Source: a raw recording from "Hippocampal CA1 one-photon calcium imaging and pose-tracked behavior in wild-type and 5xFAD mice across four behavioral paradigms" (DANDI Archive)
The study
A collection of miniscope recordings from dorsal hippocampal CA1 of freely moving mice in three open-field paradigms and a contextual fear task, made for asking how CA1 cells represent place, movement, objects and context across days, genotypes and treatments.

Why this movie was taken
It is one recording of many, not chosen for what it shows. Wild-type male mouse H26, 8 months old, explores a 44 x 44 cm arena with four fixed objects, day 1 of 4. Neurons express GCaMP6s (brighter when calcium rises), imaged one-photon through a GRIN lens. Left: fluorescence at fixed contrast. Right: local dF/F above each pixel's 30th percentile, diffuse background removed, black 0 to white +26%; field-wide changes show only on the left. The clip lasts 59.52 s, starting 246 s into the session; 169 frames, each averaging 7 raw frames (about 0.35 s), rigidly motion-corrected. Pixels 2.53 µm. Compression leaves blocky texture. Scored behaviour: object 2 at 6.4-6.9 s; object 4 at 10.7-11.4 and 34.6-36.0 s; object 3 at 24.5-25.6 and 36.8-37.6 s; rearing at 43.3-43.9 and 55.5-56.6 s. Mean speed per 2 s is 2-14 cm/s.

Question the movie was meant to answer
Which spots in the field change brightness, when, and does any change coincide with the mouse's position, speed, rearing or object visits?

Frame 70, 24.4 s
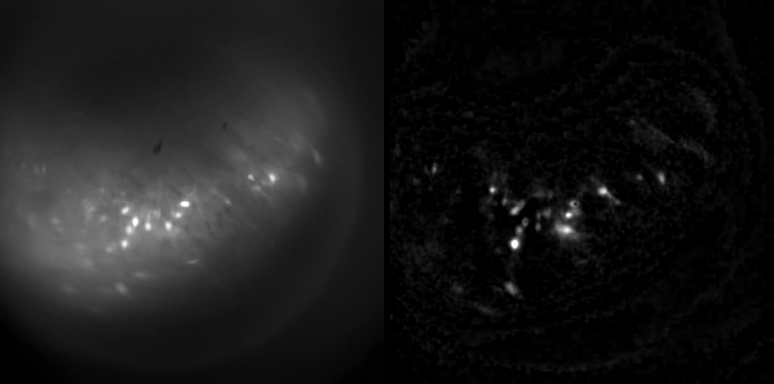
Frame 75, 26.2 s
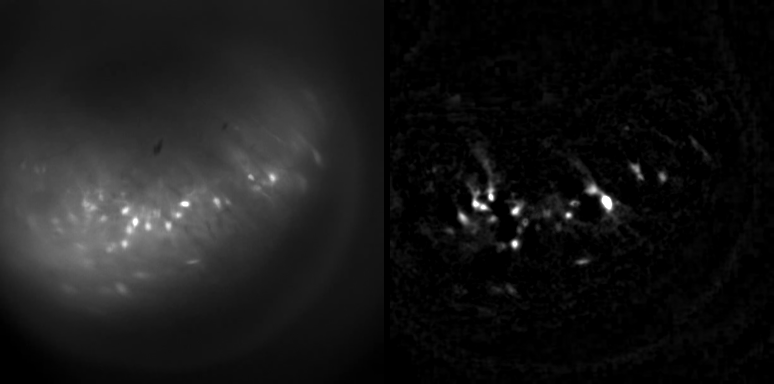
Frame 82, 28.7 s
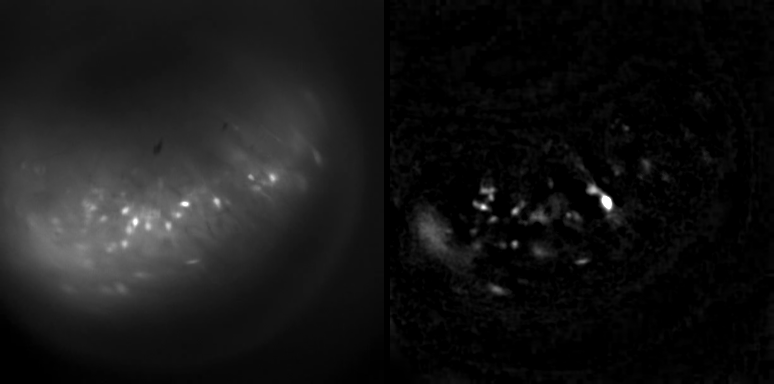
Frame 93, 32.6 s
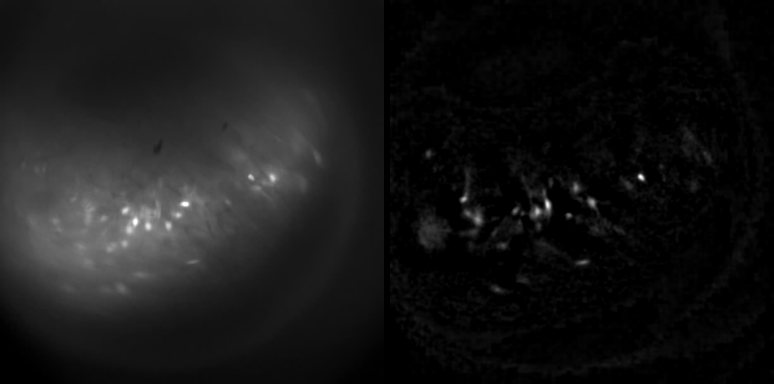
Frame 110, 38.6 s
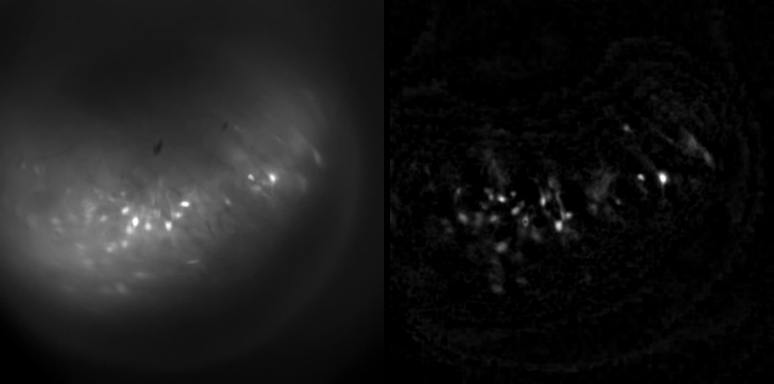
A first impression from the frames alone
The persistent far-arc neuron has an earlier episode, and both onsets fall around object 3 visits. A source at what looks like the same position is faint at 23.7 s, clear from 24.4 to 26.9 s and gone by 28.7 s, around the object 3 visit at 24.5-25.6 s. It ramps again from about 36 s, around the second object 3 visit at 36.8-37.6 s, then stays on for over 20 s. The notes call this cell silent before 36 s and find little repetition between visits, so this match revises both points. Both rises start just before contact, so approach or place near object 3 fits as well as the object. The cell may also be captured by a sustained state after its second activation. It was picked after looking at many sources, and there are only two visits, so chance is a serious alternative.

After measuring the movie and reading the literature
A cell's two rises: real, object link unproven
One brain cell in a mouse's hippocampus brightened briefly and later for over 20 seconds, both times starting shortly before the mouse touched the same object, but two visits in one minute cannot show that the object mattered, and three days later the same cell brightened for about 30 seconds with no scored object visit.

The decisive test of the object link, this cell's trace against position and every object 3 entry over the session and four days, could not be run. What follows supports two rises in one cell, not a cause.

The cell at the far end of the bright arc is active twice. Episode 1 leaves baseline at 23.0-23.4 s, peaks at 25.2-25.9 s and ends by about 29 s; the second rise begins between 34.0 and 36.1 s depending on threshold and plateaus from 38.3 s. Fitted centres agree within about 1-2 px, registration is stable to 0.1 px and the unprocessed left panel shows both rises. The first reader was right that the cell was not silent before 36 s.

Two details change. At most thresholds the second rise starts in or near the object 4 visit, partly contaminated by a neighbour. And another source overlapping the soma lights up at 53-58 s. The lower soma stays above baseline then, but unmixing shows the cell's own component dipping at 55-57 s, so unbroken elevation to the end is likely rather than proven.

Is it about object 3? Both of two visits were preceded by a rise. Across 73 sources, counts of cells with onsets before both visits were 2-5 and a lag-matched null reached them 5-61% of the time, depending on settings. The cell's own shuffle p is 0.012, but some source does as well in 57% of common shifts. One test goes the other way: by size of rise the cell ranks first, and only 2.4% of common shifts produce any source as large. That score was chosen afterwards and favours large plateaus, yet it keeps an approach or place field open. In two other mice, none of 13 visit pairs showed a significant excess.

On day 4 what is very probably the same soma rises at about 20 s and stays elevated for some 32 s with no scored object visit. Contact is therefore not needed for a long elevation. Whether slowness is this cell's habit is less clear: by fixed level it ranks second of 61 on day 4, by half maximum tenth. Consistent speed tuning and general centre entry were not seen; arousal, cell type, heavy expression and persistent firing are untested.

Firing just before landmarks is described for CA1 (PMC5321734), and persistent firing is known in CA1 cells in vitro (PMC7072216). The record mentions no such cell, and no source paper was found. What is left is one unproven example, and a 60 s excerpt with two visits could produce it by chance.

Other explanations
1. Place or approach code near object 3 (about 20%). For: 2 of 2 visits preceded by a rise; both contacts coincide with wall-to-centre crossings at 24.7 and 36.8 s; the rise-size test at 2.4%. Against: other centre entries at 1.3, 7.1, 11.5 and 33.0 s show no comparable rise; the second elevation spans centre, wall and corner; the day 4 rise occurs by the wall and into a corner. A local field is untested without x,y.
2. Object 3 identity or contact cell (about 4%). Against: starts before contact, outlasts it by over 20 s, long rise on day 4 without scored object visits.
3. Sustained state triggered by the second activation (about 4%). Spikes were not recorded and two onsets cannot show a trigger.
4. A neighbour, motion, focus or processing artefact producing the two main episodes (about 2%). Against: registration within 0.1 px, both rises on the left panel, soma-shaped footprint. For: neighbours do contaminate 34.4-35.8 s and 53-58 s.
5. Remaining about 5%: unrecorded causes such as arousal. Interneuron, heavy expression or non-neuronal identity (CAG promoter) would be compatible with the best reading and is untested. Speed correlates 0.39 on day 4 and -0.12 on day 1, giving no consistent speed code.

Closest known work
Nearest opened: PMC5321734 (passages): deep CA1 cells in mice on a treadmill fire slightly before or within landmarks, often at several. Same: rise before reaching a cue. Differs: repeating fields at landmarks on a belt; here two visits, free movement, and elevation lasting over 20 s. Left as new: one unproven single-cell example.
PMC8775446 (passages): CA1 GCaMP miniscope during free exploration of a circular track; 25% of place fields formed at first arrival, mean latency 247 s; says cue-specific cells are hard to separate from ordinary place cells. Differs: no objects, repeated visits required.
PMC7072216 (passages): cholinergically induced persistent firing in mouse CA1 cells in vitro, with the role of TRPC channels in vivo left open. Differs: patch clamp with spikes.
PMC9744181 (opened, no passage matching 'object'): CA1 microendoscope imaging in a novel open field.
PMC12677530 and PMC12483510 (abstracts only): objects and distal CA1; calcium dynamics of place-field formation. Not read in full, so they could hold closer cases.

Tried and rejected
Motion or focus: rejected by registration. Two different cells in the two episodes: disfavoured by footprint fits, displacement control and a shared NMF component. Persistence wholly due to the overlapping source: disfavoured by the lower soma, although the NMF dip at 55-57 s points the other way. Consistent speed code and general centre-entry code: not seen. Field-wide excess of object-locked onsets: not shown in three movies; the same detector found 214, 261 and 671 onsets, but power with two visits is low. The source list of a check misplaced this cell's disc by about 3 px; its cell-specific numbers were discarded. Day 4 identity: static soma r 0.98 within 2 px, active footprint r 0.69 as first measured and 0.86 at best alignment, so identity is likely, not certain.
Averaging and processing: 7-frame averaging (0.35 s) blurs onsets by less than the 1-2 s leads; the 30th-percentile baseline sets dim periods to 0 and can hide weak activity, so the left panel was used as a check; white clips at +26%, so the plateau's height is a lower bound on the right. The excerpt is 60 s of a 10-minute session: it could by itself have produced a two-for-two match.

